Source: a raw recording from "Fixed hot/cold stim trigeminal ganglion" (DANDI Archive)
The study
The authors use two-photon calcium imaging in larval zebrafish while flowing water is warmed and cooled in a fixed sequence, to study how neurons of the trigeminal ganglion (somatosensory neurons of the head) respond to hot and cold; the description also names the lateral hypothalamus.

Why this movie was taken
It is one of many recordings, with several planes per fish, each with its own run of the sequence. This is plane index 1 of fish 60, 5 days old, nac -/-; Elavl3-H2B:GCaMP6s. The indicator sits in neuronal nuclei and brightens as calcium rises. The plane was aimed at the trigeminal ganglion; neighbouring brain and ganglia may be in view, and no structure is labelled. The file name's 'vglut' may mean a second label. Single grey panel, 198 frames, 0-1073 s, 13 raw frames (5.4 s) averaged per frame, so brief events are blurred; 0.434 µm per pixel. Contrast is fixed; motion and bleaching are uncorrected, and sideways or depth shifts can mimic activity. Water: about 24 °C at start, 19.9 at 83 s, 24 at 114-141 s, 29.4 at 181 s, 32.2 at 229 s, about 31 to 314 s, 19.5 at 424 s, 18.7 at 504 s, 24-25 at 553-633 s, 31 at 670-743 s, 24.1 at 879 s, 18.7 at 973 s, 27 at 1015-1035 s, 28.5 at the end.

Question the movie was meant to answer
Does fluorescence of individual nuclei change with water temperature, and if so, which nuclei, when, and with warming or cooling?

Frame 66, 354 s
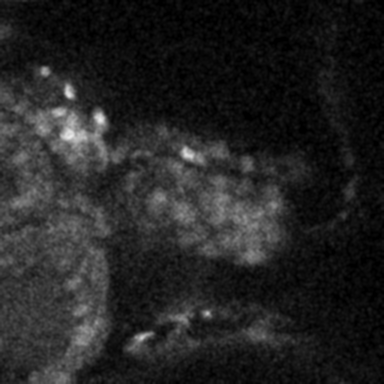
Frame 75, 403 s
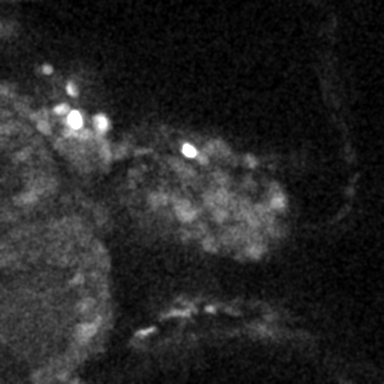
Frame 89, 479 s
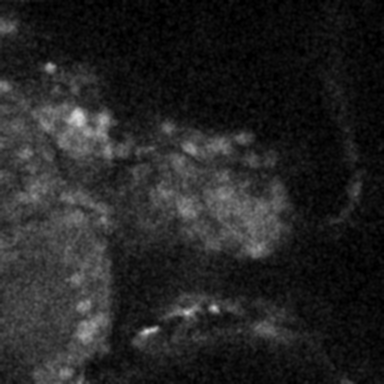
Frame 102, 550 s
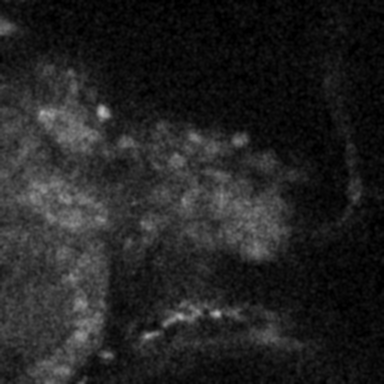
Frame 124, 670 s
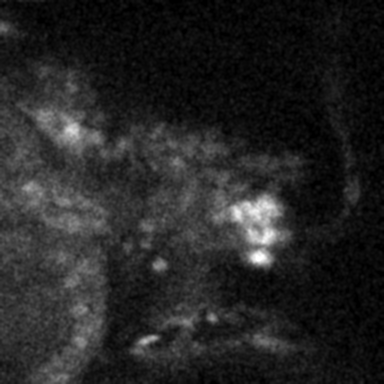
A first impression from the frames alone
Fast and slow long coolings recruit different mixtures of cold-responsive neurons. Seen: in the first long cooling (about 31 to 19.5 °C in 110 s) the main wedge nucleus and a wedge-edge nucleus become extremely bright at 398-425 s and one margin neuron dominates. In the second (31 to 18.7 °C in about 230 s) those wedge nuclei are much weaker, while a row of at least three margin nuclei is very bright at 915-948 s. Inference: wedge cells may prefer fast cooling and row cells slow or prolonged cooling. Adaptation, sensitization by the earlier cold or a slightly different depth could also shift the mixture.

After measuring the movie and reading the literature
Two coolings, two mixes of cold-responsive head neurons
In one young zebrafish, two long coolings of the water lit overlapping but differently weighted sets of cold-responsive nerve cells, but the second cooling was not steadily slow, always came second and was imaged at a slightly different depth, so the difference cannot be called a preference for fast or slow cooling.

The test that would decide this, shuffled ramp rates and orders in a volume, cannot be run on these movies, and a depth-matched comparison failed (14). What follows is therefore description plus inference.

Seen. In this fish the two long coolings weight cold-responsive nuclei differently. Both wedge nuclei (2 of 2) give less signal in the second cooling (areas 102 to 74, 99 to 74), and all four row nuclei measured give more (33). Two corrections to the first reader: the main wedge nucleus still reaches the display ceiling in the second cooling, for 3 frames instead of 17, and the central row nuclei clip in both. Nor is it a swap: other margin nuclei peak in the first cooling or its hold (12), and over the whole movie 7 of 30 cold-selected regions favour each cooling, with 16 similar (20).

The 'fast and slow' label fails on the stimulus. The second cooling falls at 0.086 °C/s, pauses, then falls at 0.090 °C/s; the first falls unbroken at 0.13 °C/s (33). Rate is confounded with starting temperature, interruption and order.

Plane 0, a separate run of the same fish, repeats the wedge bias in both nuclei. In the row, two positions keep the bias weakly (39/47 and 27/45) and the brightest reverses (66/29); the distal cell is nearly silent in the slow part (16, 33). In two other fish most biased cells favour the first cooling (28 against 2 of 47; 5 against 1 of 11). Plane 4 is unusable because of a field-wide brightening (20).

The last segment of the second cooling nearly repeats the opening pulse. The main wedge nucleus responds alike to both. The distal row nucleus does not in plane 1 (0.06 against 0.85), but in plane 0 its mean moves only from 0.57 to 0.67. Across five movies, 37 of 136 regions are larger late, 13 larger early, and the rest little changed (33, 34). So a history effect is possible for a few cells and is not general.

Inferred. Wedge cells behave like adapting cold receptors, known from mammals (27) and flies (31). The supporting model is weak: only 6 of 15 fits beat the mean on the second cooling, the four wedge and wedge-edge fits among them (R2 0.14 to 0.69), and 6 of 7 row fits fail (18).

Depth (eye-edge correlation 0.54 at the two peaks; 21), 5.4 s averaging, clipping and spontaneous firing could each make part of the row difference. No source result was found (2).

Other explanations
1. Row cells truly prefer slow or prolonged cooling (about 10%). For: A, B and D fire at 800-880 s in plane 1. Against: plane-0 D reaches only 0.16 in that part and peaks 0.84 after the -0.089 °C/s segment; plane-0 brightest row nucleus prefers the first cooling (33).
2. Wedge cells prefer fast rate as such (about 20%). For: larger at -0.13 °C/s in 2 planes. Against: rate is confounded with depth of fall, starting temperature, interruption and order; no trial separates them.
3. Depth shift alone (about 20%). For: eye-edge line 0.54 in plane 1 and 0.74 in plane 0 between peaks (21); some neighbouring margin nuclei dim in cooling 2 (plane 0 (250,153) 0.34 to 0.17; plane 1 (222,147) 0.35 to 0.33, (227,154) 0.32 to 0.24; 34). Against: wedge and distal biases keep direction in plane 0.
4. Order or history gain-up in row cells (about 15%). For: D, early pulse peak 0.06 against late 0.85 in plane 1. Against: means in plane 0 are only 0.57 against 0.67 (34); over cold-selected ROIs 37 of 136 are larger late, 13 of 136 larger early, the rest within 0.1, median change near zero (34).
5. Spontaneous or movement-linked firing in row cells (about 25% contributor). For: row C peaks in 31 °C water; one-off peaks in several nuclei (12, 15). Not testable without behaviour.
6. Clipping, duplicate frames or bleaching as the whole cause (under 5%): no duplicates (9); opposite biases coexist.
Percentages overlap, as causes can add.

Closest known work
Nearest: PMC4591370 (passages opened, 27), a model of mammalian cold endings with TRPM8 desensitization; response depends on rate of fall and adaptation (-0.6 to -1.2 °C/s against -0.033 °C/s). Same: adapting cold cells answer faster falls more. Differs: model and mouse cornea, faster ramps, single endings. Left as new: only the same-cell comparison of two coolings in a larval zebrafish ganglion region.
PMC10572325 (passages opened, 31): fly larval cold nociceptors, fast (-2 to -6 °C/s) against slow (-0.12 °C/s) falls. Same: fast/slow comparison. Differs: one cell class; its 'slow' is about the faster ramp here.
PMC5492152 (passages opened, 32): mouse cold fibres differ in dynamic and static response. Same: heterogeneity. Differs: no ramp-rate or order comparison in the passages read.
PMC12151342 (passages opened, 26): zebrafish thermal behaviour; no trigeminal cooling recording in the passages read.
PMC10770330 and PMC10624821 (abstracts only; 28, 22): rapid cooling in worms, rate tracking in flies; distant.

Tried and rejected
Duplicate frames: none (9). Depth matching by image similarity: no cooling-1 frame matched the cooling-2 peak well in the lateral cluster (best about 0.84-0.85; 14). First population count (17) included hot plateau and flashes; replaced by cold-only windows (20). Model constants not used (clipping). Row A against plane-0 brightest row nucleus: offset about 5 pixels and an adjoining nucleus, so reported by position, not identity. History gain-up as the main row explanation: demoted after the rate-matched count (34). ROIs in planes 0, 1 and 3 may be the same cells, so 136 is not 136 independent neurons. All five openings and ten searches used.

